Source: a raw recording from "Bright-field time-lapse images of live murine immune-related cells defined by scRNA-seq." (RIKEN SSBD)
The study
The depositors filmed single live mouse cells, isolated each with an automated cell picker, and profiled it by single-cell RNA sequencing, which gave its type. One set covers three cell lines (T cell, leukemia, hematopoietic progenitor); the other covers primary CD4+ T, CD8+ T and B cells from blood.

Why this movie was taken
It is one of many recordings in a collection pairing label-free movies with sequencing-defined cell types, and was not chosen for what it shows. This cell was assigned to the leukemia line; the lines were imaged as a mixture (inferred from the file name). No treatment or control is recorded; medium, temperature and substrate are unknown. Greyscale bright field, one focal plane, 20x objective, no reporter: brightness is optical contrast and depends on focus. 30 frames, 1 min apart, 0 to 29 min. The 32 x 32 µm crop appears re-centred on the cell in each frame (inferred), so travel across the dish cannot be read. Frames were enlarged 4x to 0.08 µm per pixel with one fixed contrast; none were dropped or averaged.

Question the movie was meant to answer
What do the shape, outline and internal texture of this live cell look like over about half an hour, and do they change?

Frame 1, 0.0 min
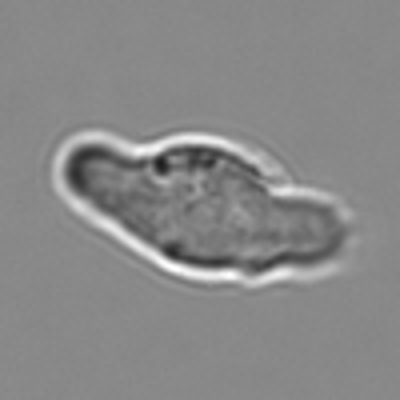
This is a single living mouse leukemia cell, a blood-cell type that would round up if nothing pulled on its surface. Its shape is set by the actin cortex under the plasma membrane: in other leukocytes, actin polymerization pushes protrusions out, myosin II contraction squeezes the cortex and draws in the rear, and the stiff, bulky nucleus is carried along in the body. Without a label, contrast comes from refractive index and focus, so the movie can test how quickly the outline and internal texture are remodelled over half an hour, but not which molecules do it or how far the cell travels.

The cell starts out strongly elongated, roughly 23 µm long and 9 µm across its middle, so its cortex is already under asymmetric force. A swollen body, which probably holds the nucleus, extends into a blunt lobe at each end. One lobe has a thick, sharp rim; the other has a fainter edge at its tip, perhaps because it is thinner, flatter or moving. Front and rear cannot yet be assigned. Small dense granules, possibly vesicles or lipid droplets, cluster beneath the membrane on one flank. The continuous outline and absence of obvious blebs suggest a viable, polarized cell.

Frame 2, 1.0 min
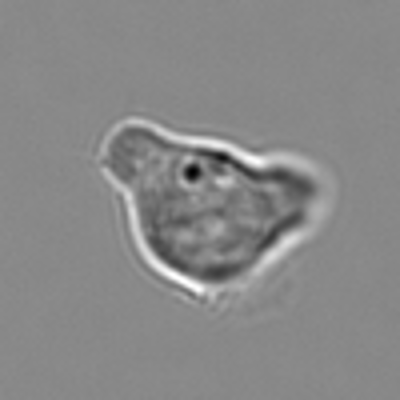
The cell is pulling in along its long axis and bulging sideways, so the elongated shape was a transient state rather than a fixed one. In one minute it shortens from about 23 to 18 µm, while its body deepens from about 9 to 12 µm on the flank opposite the granules. Cytoplasm and probably the nucleus are being redistributed into the body as both lobes shrink. Myosin II contraction or loss of adhesion at the ends could each do this.

One lobe is now a narrow knob and the other a taper with a broad, blurred edge, perhaps lifted out of focus. The thick rim has changed ends, so the earlier rim contrast is not a stable sign of front or rear. Beyond the bulging flank a faint, irregular fringe appears, possibly a thin membrane sheet starting there. One dense granule, probably the one seen before, now sits deeper beneath its flank, suggesting that the interior moves with the cortex.

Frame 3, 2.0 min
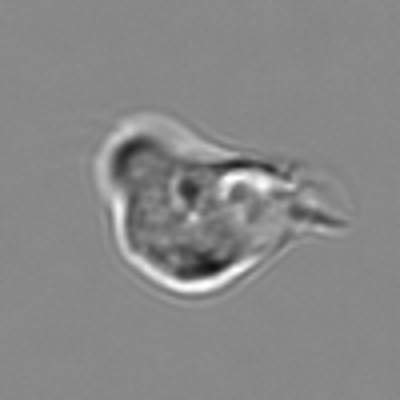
The cell is now remodelling its two ends differently: the tapered lobe thins into an appendage while the opposite knob broadens and merges with the body. The appendage is a dense spike about 5 µm long, edged by a very faint, rounded film that is probably thin membrane spread out or lifted from the dish. Actin-driven extension could produce this, but so could a tail left attached as cytoplasm drains back into the body, so front and rear are still unassigned. End-to-end length recovers to about 20 µm, mostly through this thin process, so the bulk of the cell stays compact.

The granule-bearing flank has caved in between knob and appendage, and a curved, very bright crease about 5-6 µm long has appeared just inside it, near the spike's base. This is probably slack surface folding as the cytoplasm behind it is drawn away, although two overlapping layers could look similar. The fringe beyond the bulging flank has gone and the membrane there is smooth, so the sheet suggested earlier did not develop. The dense granule has paled and smeared, perhaps as the cell tilts or its contents shift in depth; this need not mean it is dissolving.

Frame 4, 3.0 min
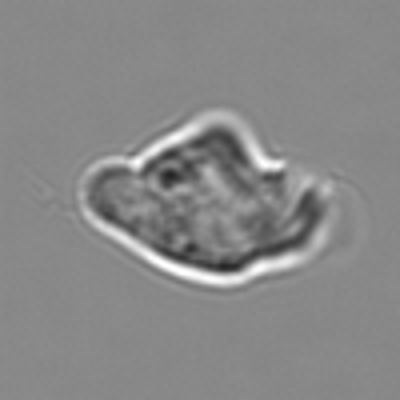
The cell is refilling its appendage, which weakens the idea of a tail left behind as cytoplasm drained out. The thin spike has become a thicker, curved arm continuous with the flank opposite the new hump, and the faint rounded film still extends beyond its tip, somewhat broader. Because the film persists over two frames, it is probably a thin actin-supported sheet, although an out-of-focus edge could look similar. At the other end, faint thin strands trail about 5 µm beyond the tip of the blunt lobe; weaker ones fanned from the same end a minute ago. They are probably retraction fibres drawn out as that lobe pulls off the dish, which would make it the rear, though fine filopodia or attached debris cannot be excluded.

The opposite flank, concave a minute ago, now rises into an angular hump, with indentations separating it from the blunt lobe and from the arm. Local cortical contraction could pinch these and push cytoplasm or the nucleus into the hump. End-to-end length stays near 20 µm, so this is mainly redistribution. Granules are crisp again, including one ringed dense body near the indentation by the blunt lobe, supporting a focus shift rather than their loss.

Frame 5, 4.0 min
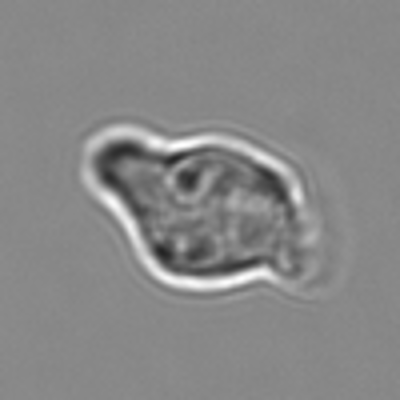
The cell now shows its clearest polarity so far: a broad end bordered by the thin film, and a narrow, dense-rimmed knob opposite. The curved arm and the gap beside it are gone, so the arm has probably been absorbed into the advancing body or the gap filled with cytoplasm. The film has lasted three frames and now skirts most of that end, with small irregular folds at its base, as expected of an actin-supported lamella. In migrating leukocytes, such a sheet usually leads and a contracted knob (uropod) trails; that is probably the arrangement here, but the re-centred crop cannot confirm travel.

The angular hump has relaxed into a smooth arc while the former blunt lobe has narrowed behind a neck, consistent with myosin-driven squeezing of the rear or passive cytoplasmic flow forward. The ringed dense body persists beneath the same flank, near the neck, so it is probably a stable organelle or inclusion carried with the interior. The granules on the other flank look coarser, which may be only focus.

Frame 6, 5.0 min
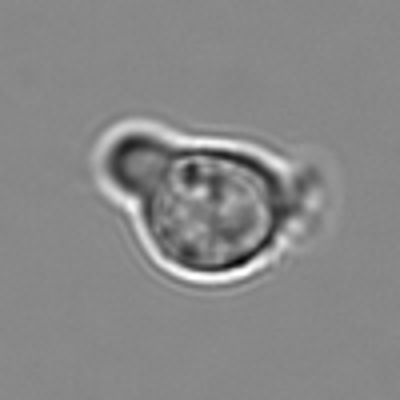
The cell is drawing its body into a compact, nearly round shape about 11 µm across while keeping both specialized ends, so contraction has not erased its polarity. Higher cortical tension, or reduced adhesion letting the body round up, could do this. The knob is now a smooth lobe behind a sharper neck, and its interior is even while granules stay in the body. This weakens the uropod reading a little, because uropods in other leukocytes often hold organelles; pressure-driven bulging of cytoplasm through the neck is an alternative, though the knob may simply lie out of focus.

At the opposite end, the film has become a smaller, crumpled fan with dense and bright folds, shifted along the margin toward the flank with the ringed body. The sheet is probably ruffling or partly retracting as the cell redirects its protrusion. The ringed body remains near the neck, but its ring is less complete; inner arcs along the rounded edge may be optical rather than nuclear envelope.

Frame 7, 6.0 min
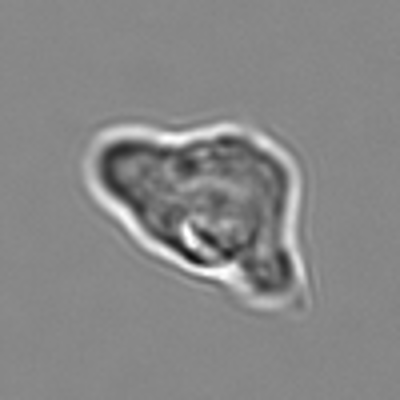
The cell has given up its rounded shape within a minute and become a broad triangle, so the rounding was a brief contraction. The neck has opened and the former knob is now a wide lobe merging with the body, with granular texture reaching into its base. Relaxation of a contracted cortical ring there would let cytoplasm flow back, which weakens the reading of the knob as a settled uropod.

At the other end, the crumpled fan has gone and a stubby, granule-containing lobe about 3.5 µm wide projects toward the flank opposite the ringed body, with only a faint edge at its tip. The cell has probably replaced its sheet with a thicker protrusion, so the fan's earlier shift toward the ringed body was not sustained. Beside the new lobe's base, a sharp curved crease has appeared inside the flank, perhaps a fold in the cortex or a cleft against the nucleus; a vacuole is also possible. The dense body remains near the old neck, but its ring is no longer clear.

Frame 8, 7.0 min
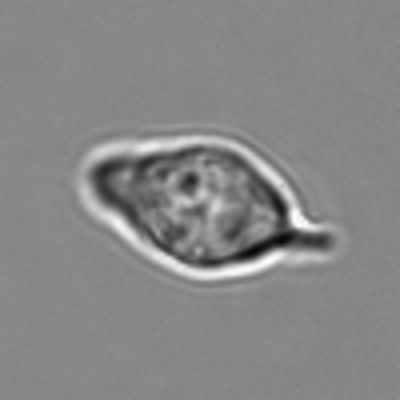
The cell is emptying its stubby protrusion and tightening into a lemon-shaped body, so the lobe was another short-lived extension. In its place is a dense, straight process about 3.5 µm long and under 2 µm wide, with no visible granules or film at its tip. Cytoplasm probably drained back into the body, leaving a tether, though the lobe could have retracted entirely and a new process grown. A similar spike at 2 min thickened within a minute, so this one need not be a tail. Losing the film weakens the case for this end being a settled front.

The opposite lobe narrows slightly, perhaps as the cortex contracts there again. The curved crease has vanished as the flank smooths outward, which favours a fold or cleft that opened over a lasting vacuole, although a focus shift could hide either. The dense body is sharp again, with a partial halo, and lies deeper beneath its flank, so the interior is being rearranged along with the outline.

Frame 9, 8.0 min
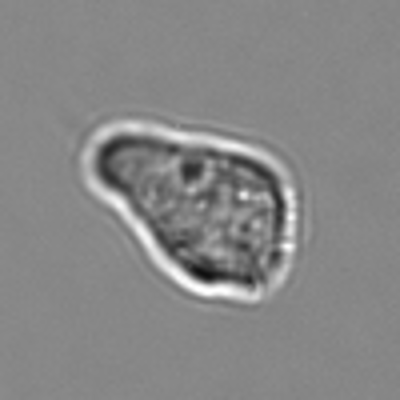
The cell has taken up its thin process and broadened that end into a blunt face about 10 µm wide, opposite a smooth, rounded lobe. The process disappears within a minute, so it was not a lasting tail; either it retracted, or the body swelled forward around its base. A small pale fold remains at the corner near its former site, and fine bright beads line the adjoining margin. These are probably small ruffles or the start of a new actin-rich edge, though optical fringes could also look beaded. The broad-and-narrow arrangement resembles that at 4 min, so this end may be a favoured site of protrusion even though no single protrusion lasts there.

The opposite lobe looks fuller and evenly textured, while granules fill the main body. A very faint strand about 3 µm long again trails outward from this lobe, as at 3 min, so it is probably the trailing end. The dense body now lies against its flank again, broader and less round, so its deeper position a minute ago was temporary. The finer texture throughout the body may partly reflect a focus change.

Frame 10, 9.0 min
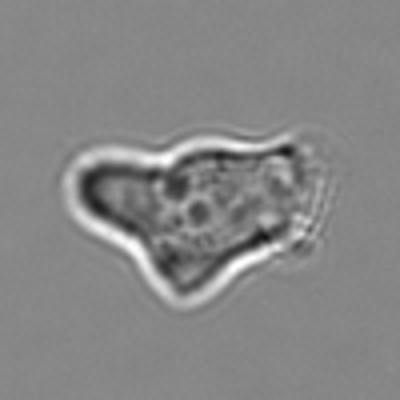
The cell has extended a broad, thin sheet from its blunt face, so the beaded margin a minute ago was probably the start of a new protrusive edge. The sheet reaches about 2-3 µm beyond the granular body and carries curved folds and a small dense tuft at one corner, as expected of a ruffling, actin-supported lamella. Its return strengthens the case that this end is the favoured front, despite gaps between protrusions.

Behind it, the body narrows and both flanks draw inward, while the flank opposite the dense body juts into a sharp corner. Cortical tension pulling against a local attachment could shape that corner, as could a pocket of displaced cytoplasm. The rear lobe remains smooth, with an indentation re-forming beside the dense body.

A second round, ringed body about 1.6 µm across now stands out deeper inside, either a vesicle or nucleolus coming into focus. The apparent inward shift of the dense body at 7 min may therefore have confused two structures.

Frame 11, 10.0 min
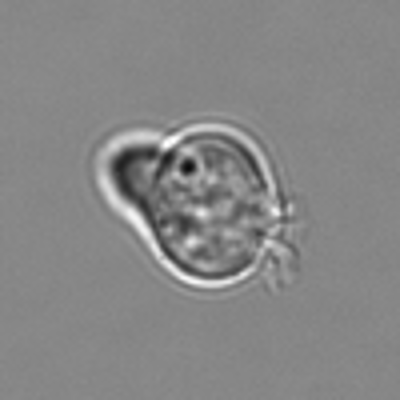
The cell is contracting into a compact body again, and its front sheet collapses as it does so. Within a minute both flanks bow outward into a smooth oval about 10 by 12 µm, and the sharp corner disappears, so any anchor there was brief or the corner was only displaced cytoplasm. A global rise in cortical tension or loss of adhesion could drive this. The broad sheet is now a tuft of thin, crumpled folds and strands reaching 2-3 µm from the body, probably ruffles or retraction remnants. It stays at the same end, so polarity survives, much as at 5 min. Two similar sheet-then-rounding episodes suggest repeated cycles, but not a fixed rhythm.

The smooth rear lobe shortens behind a sharper neck, and a dark arc crosses its base, possibly a cortical constriction or the lobe overlapping the body at another height. One ringed dense body is now very crisp; which of the earlier two it is remains uncertain, because a second dark patch lies against the neck.

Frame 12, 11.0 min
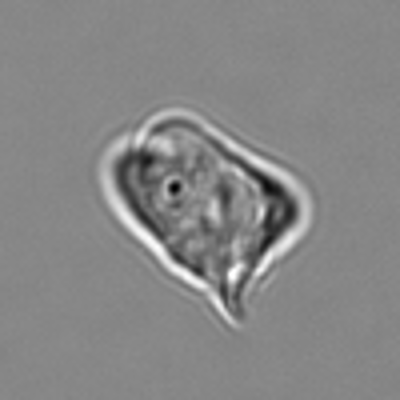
The cell has ended its rounding within a minute and rebuilt the front end as two different protrusions. At the corner nearer the ringed body's flank, it pushes out a smooth, granule-free lobe about 3 µm deep, with an inner arc separating it from the granular interior. Cytoplasmic pressure probably inflated this pocket where the cortex was weak: in Dictyostelium blebs, the original cortex briefly persists as an actin scar behind the detached membrane (PMC6375592). A nuclear edge or overlap in depth could look similar. At the other corner, a tapered spike about 3.5 µm long has formed as the crumpled tuft disappears, either from gathered folds or from a newly stretched attachment.

The rear lobe is largely absorbed, leaving a shallow notch, and the dark arc across its base has shrunk to a short segment at that notch, consistent with a constriction relaxing. Beside the notch the ringed body's flank bulges as a clear, thin-rimmed dome, so the body probably still overlaps the rear at another height. The crisp ringed body now lies farther from the notch while a dark patch stays beside it, supporting two separate structures.

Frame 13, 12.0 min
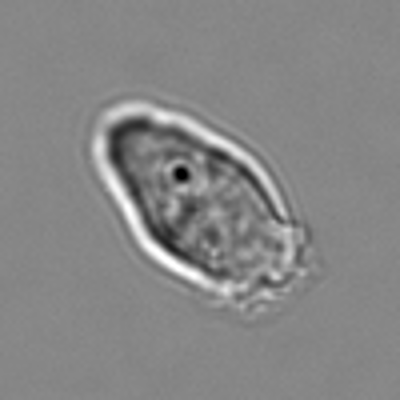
The cell has stretched along its front-rear axis again and restored a single ruffled front in place of the two competing protrusions. It lengthens from about 17 to 20 µm, fan included, and a crumpled fan about 8 µm wide spans the end where the smooth lobe and spike stood. Granular cytoplasm now reaches the base of this fan, so the lobe was probably refilled or drawn in; blebs in Arp2/3-depleted T cells swell and retract within about a minute (PMC7028084). The spike was not a lasting attachment. The steep, smooth flanks stop abruptly at the folds, consistent with a thin, actin-rich front beside a tenser cortex. This is the third time such folds have formed at this end, after about 5 and 9-10 min, which strengthens its identity as the favoured front.

The rear is now a smooth taper without a notch. The dark patch has vanished with that notch, so it was probably a fold's shadow, weakening the earlier case for a second structure. The ringed body is darker, probably from focus, and lies farther from the rear tip as the rear extends behind it.

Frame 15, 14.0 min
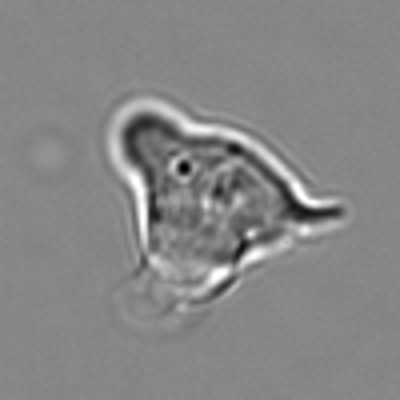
The cell first loses its crumpled fan without rounding up, and then splits the same end into two fronts. At 13 min only a short stub is left from the fan, but the smooth, pear-shaped body stays about 17 µm long and 9 µm wide, as before. A front can therefore collapse without the general compaction seen at 5 and 10 min, so local withdrawal of the sheet, rather than a rise in tension over the whole cortex, probably ended this one. Within the next minute the front widens into a triangle: a dense spike about 4 µm long extends from the ringed body's flank, and a faint, rounded film spreads about 5 µm beyond the opposite corner. Actin polymerization probably supports the film, while the spike could be a new extension or a stretched attachment. The edge between them is concave and creased, as if under tension. At 11 min the spike stood at the opposite corner, so neither corner is committed.

The rear narrows progressively behind a re-forming neck, probably as the cortex contracts. The ringed body stays near the neck without entering the even-textured rear lobe, perhaps held in the body by a crowded interior.

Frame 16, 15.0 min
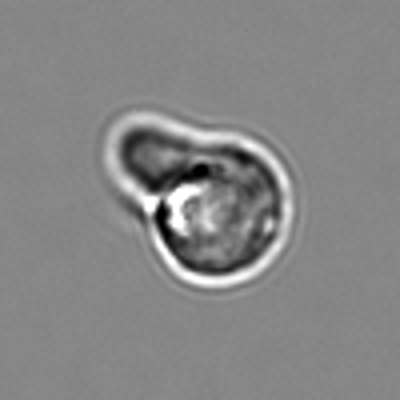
The cell withdraws both competing fronts within a minute and rounds its body to about 10-11 µm, while the rear remains a separate lobe. The spike, film and creased edge between them give way to a smooth margin, so neither extension was durably anchored. Unlike the fan's withdrawal at 13 min, this collapse comes with compaction, as at 5 and 10 min, again consistent with a rise in cortical tension or loss of adhesion.

The neck tightens unevenly: a deep cleft cuts in on the flank opposite the ringed body, while that body's own flank dips only shallowly. A dark arc with a very bright crescent inside it crosses the lobe's base, much like the arc at 10 min but stronger. Cortical contraction could fold the surface there, or the rounded body may overlap the lobe at another height, so a complete constricting ring is not shown. The dense spot at the neck is probably the ringed body, now without its halo and pressed beside this arc; the lobe still contains no distinct granules.

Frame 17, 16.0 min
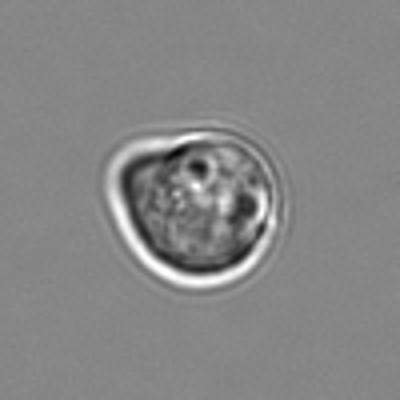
The cell absorbs its rear lobe and becomes the roundest it has been so far, about 12 by 11 µm, so even the more persistent rear is not a fixed uropod. The front was already withdrawn, and now the deep cleft opens into a smooth flank, leaving only a blunt shoulder and a shallow dip beside the ringed body. Relaxation of the neck would let cytoplasm flow back, while higher cortical tension elsewhere could push the surface toward a sphere. Fine granular texture now reaches close to the shoulder, consistent with the two compartments mixing.

The dark arc and bright crescent vanish with the cleft, favouring a surface fold or overlap over an internal structure. The ringed body regains its halo, confirming that it survived. A second dark, rounded patch about 2 µm across lies beneath the former front margin, possibly a vesicle or the base of a new fold. That margin's thinner edge suggests that it sits at another height.

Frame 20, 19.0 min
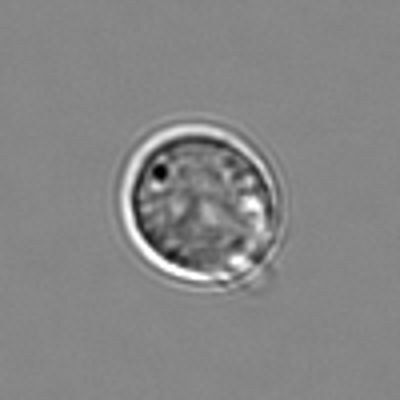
The cell completes its rounding and then begins to roughen again at its former front. The path is not smooth: at 17 min it pushes that end out to a blunt point with a thin, beaded edge, then withdraws it within a minute into a nearly perfect circle about 11-12 µm across. High cortical tension with weak adhesion would produce this shape. Rounding alone does not indicate mitosis, and no chromosome plate is evident.

At 19 min very bright folds line the former front margin, and a faint fringe lies just outside it toward the flank opposite the ringed body. These are probably new ruffles, so a trace of polarity may survive rounding.

The ringed body holds its place until 18 min, then shifts almost 3 µm along the periphery toward the former rear. The front folds do not turn with it, so simple in-plane rotation is unlikely; cytoplasmic flow, transport or tilting could move it. The second dark patch fades as the front reshapes, favouring a fold over a lasting vesicle.

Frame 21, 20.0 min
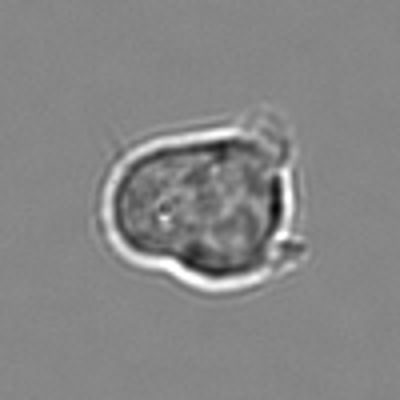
The cell breaks out of its rounded state within a minute and repolarizes with its front on the same side, so rounding did not erase its front-rear bias. The axis is not identical: its long axis has turned by roughly 40° from that at 12-15 min, so the bias fixes a broad sector rather than a precise direction. The body lengthens from about 11 to 14 µm, and the front folds give way to two protrusions: a faint, rounded film at one corner and a small dense tuft at the other, near the earlier fringe. Between them the edge is smooth and dark-rimmed, suggesting that tense cortex separates two local sites of actin-driven extension, much like the split front at 14 min. This quick return also makes mitotic rounding less likely.

A shallow indentation on the tuft's flank begins to set off a broad rear lobe, perhaps where the cortex is contracting. The ringed body, now paler and partly haloed, appears about 2-3 µm farther from the membrane, inside this lobe. The rear can therefore hold it, which weakens the earlier suggestion that crowding keeps it in the main body; flow or tilting could have moved it.

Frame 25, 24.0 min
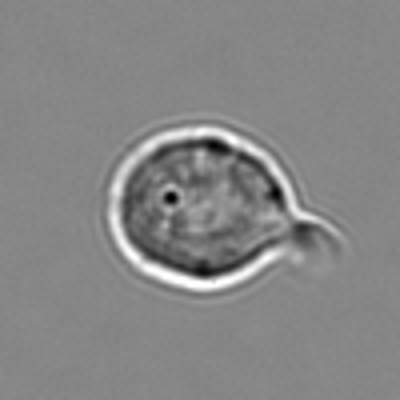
The cell collapses its split front, stays compact for about three minutes, then sends out a single process from the same end. By 21 min the film and tuft have shrunk to a small fold and the rear lobe has merged into the body, so that repolarization did not last. At 22 min the outline is a rounded triangle without extensions. A crumpled, dense tip follows at 23 min, then a blurred, curved process about 4-5 µm long, nearer the former tuft's corner. The flanks sweep concavely into its base, which fits a lamella or pseudopod under tension better than a pressure-inflated bleb. Its blur suggests that it lies above or below the body's focal plane, so attachment to the dish cannot be judged.

The ringed body turns from faint to very dark by 22 min but stays roughly 3-4 µm from the rear membrane. A focus change probably explains its contrast, so its earlier paling need not mean its contents changed. The rear cytoplasm holds it while the front is rebuilt.

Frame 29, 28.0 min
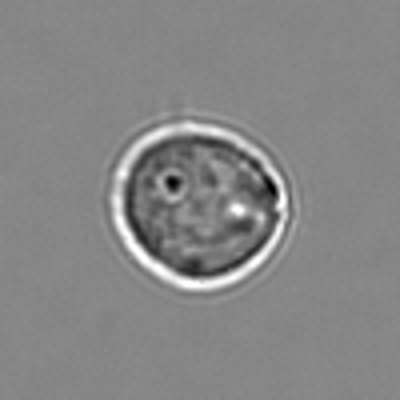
The cell withdraws its single process within a minute and then stays compact, about 11-13 µm across, from 25 through 28 min. The process was therefore not a durable anchor, and high cortical tension or weak adhesion again dominates. Since about 15 min the cell has spent most of its time rounded, with only short breakouts, so large protrusions have become rarer; the cause cannot be told from this movie.

The front has not gone quiet. Bright folds mark it at 25 min, a small notch with a faint fringe breaks its rim at 26 min, the edge smooths at 27 min, and by 28 min it is slightly pointed, with a dense bead and nick. These are probably abortive ruffles, so the polarity bias persists. A bright spot with a dark crease now lies 3-4 µm inside, either a surface fold or a fluid-filled vesicle.

The ringed body stays near the rear, although its ring looks broader, probably from focus. Its persistence and the unbroken outline argue against cell death.

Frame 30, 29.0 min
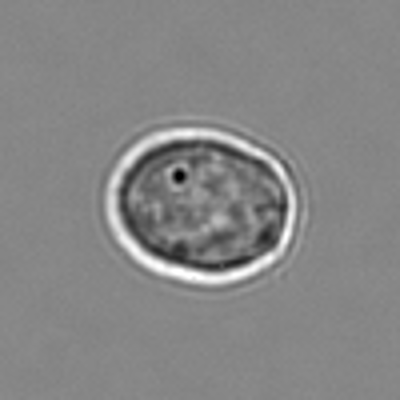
The cell eases out of its rounded state into a short oval along the same front-rear axis, lengthening by about 1 µm as its flanks draw in by a similar amount. Mild cortical squeezing of the flanks could push cytoplasm toward both ends, though tilting could also contribute. The front is now a smooth, blunt cap, set off by a shallow dip on the ringed body's flank and a slight corner opposite. It may be a weak bulge, but no sheet or process extends from it.

The bead and nick have gone and the bright internal spot has faded to a diffuse patch, favouring a transient fold over a lasting vesicle, although focus could hide either. The ringed body stays in the rear half, with a smaller, sharper core that is probably better focused.

Over 29 minutes, this viable-looking cell has repeatedly remodelled its shape within a minute while largely keeping one favoured protrusive end; whether that drove travel remains unknown.

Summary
This leukemia cell repeatedly pushes out a thin front and pulls itself back into a compact body. In other leukocytes, actin polymerization drives protrusion while myosin II tension and weakened adhesion favour rounding; the same balance probably works here, though no molecule was labelled. The cell began elongated (about 23 by 9 µm), contracted by 1 min, and by 4 min had a film-edged front and a knob-like rear. Faint strands trailing from that rear at 2-3 and 8 min are probably retraction fibres. Sheets, folds or spikes formed at the front and collapsed within a minute or two, with compaction at 5, 10 and 15 min; at 13 min a fan collapsed while the body stayed elongated. The smooth rear lobe narrowed and refilled until the body absorbed it at 16 min. The cell was almost circular at 18 min, broke out briefly at 20 min and sent out one process at 24 min. It then stayed compact, easing into a short oval at 29 min. A dense ringed body, probably the same one throughout, remained distinct in most frames, and the outline stayed unbroken, so the cell looks viable.

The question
The movie answers the question clearly for outline and partly for internal texture. The cell changes shape strongly, often between consecutive frames: elongated at 0 min, a round body with a rear knob and crumpled front fan at 5 and 10 min, nearly round at 16 min and a smooth oval at 29 min. Its body was on average 1.6 times as long as wide before 15 min and 1.15 times afterwards. Its interior stays granular, with one persistent dense body, while the rear lobe looks even-textured at 5 and 10 min. Granule sharpness, rings and patches vary with focus in this single plane, so many texture changes are ambiguous and the nucleus is never securely identified. Travel and volume cannot be judged. Three other recorded leukemia cells also ruffled and changed shape within a minute, but four cells cannot define the line.

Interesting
1. The cell rebuilds protrusions on roughly the same side, even after rounding at 16-18 min, although its axis swings by tens of degrees. An internal polarity cue, such as centrosome position or residual Rac activity, could persist; a local adhesion could also bias it. The recurrence is fairly sure, the cause unknown. Imaging actin, centrosome and a Rac sensor with dish coordinates retained would test this.

2. The cell spends more time rounded after about 15 min. Three other leukemia cells showed no such trend over their half hours: one kept a rear knob and active front to the end, and two were compact throughout. An effect of imaging shared by all cells is therefore less likely than lost adhesion or a chance quiet phase in this cell, though recording conditions may have differed. Confidence is moderate for the trend and low for any cause. Longer recordings on different coatings and light doses, plus myosin inhibition, would separate these.

3. The ringed body stalls at the neck while the rear lobe looks granule-free (10 and 13-15 min), yet lies in the rear at 20 min. A nucleus or constricted cortex may have blocked it temporarily; it could be a lipid droplet or lysosome. Lysosomes do move to the uropod in migrating dendritic cells (PMC8184920). Confidence is low, because depth is unresolved. Three-dimensional imaging with DNA, lipid and lysosome dyes would test this.

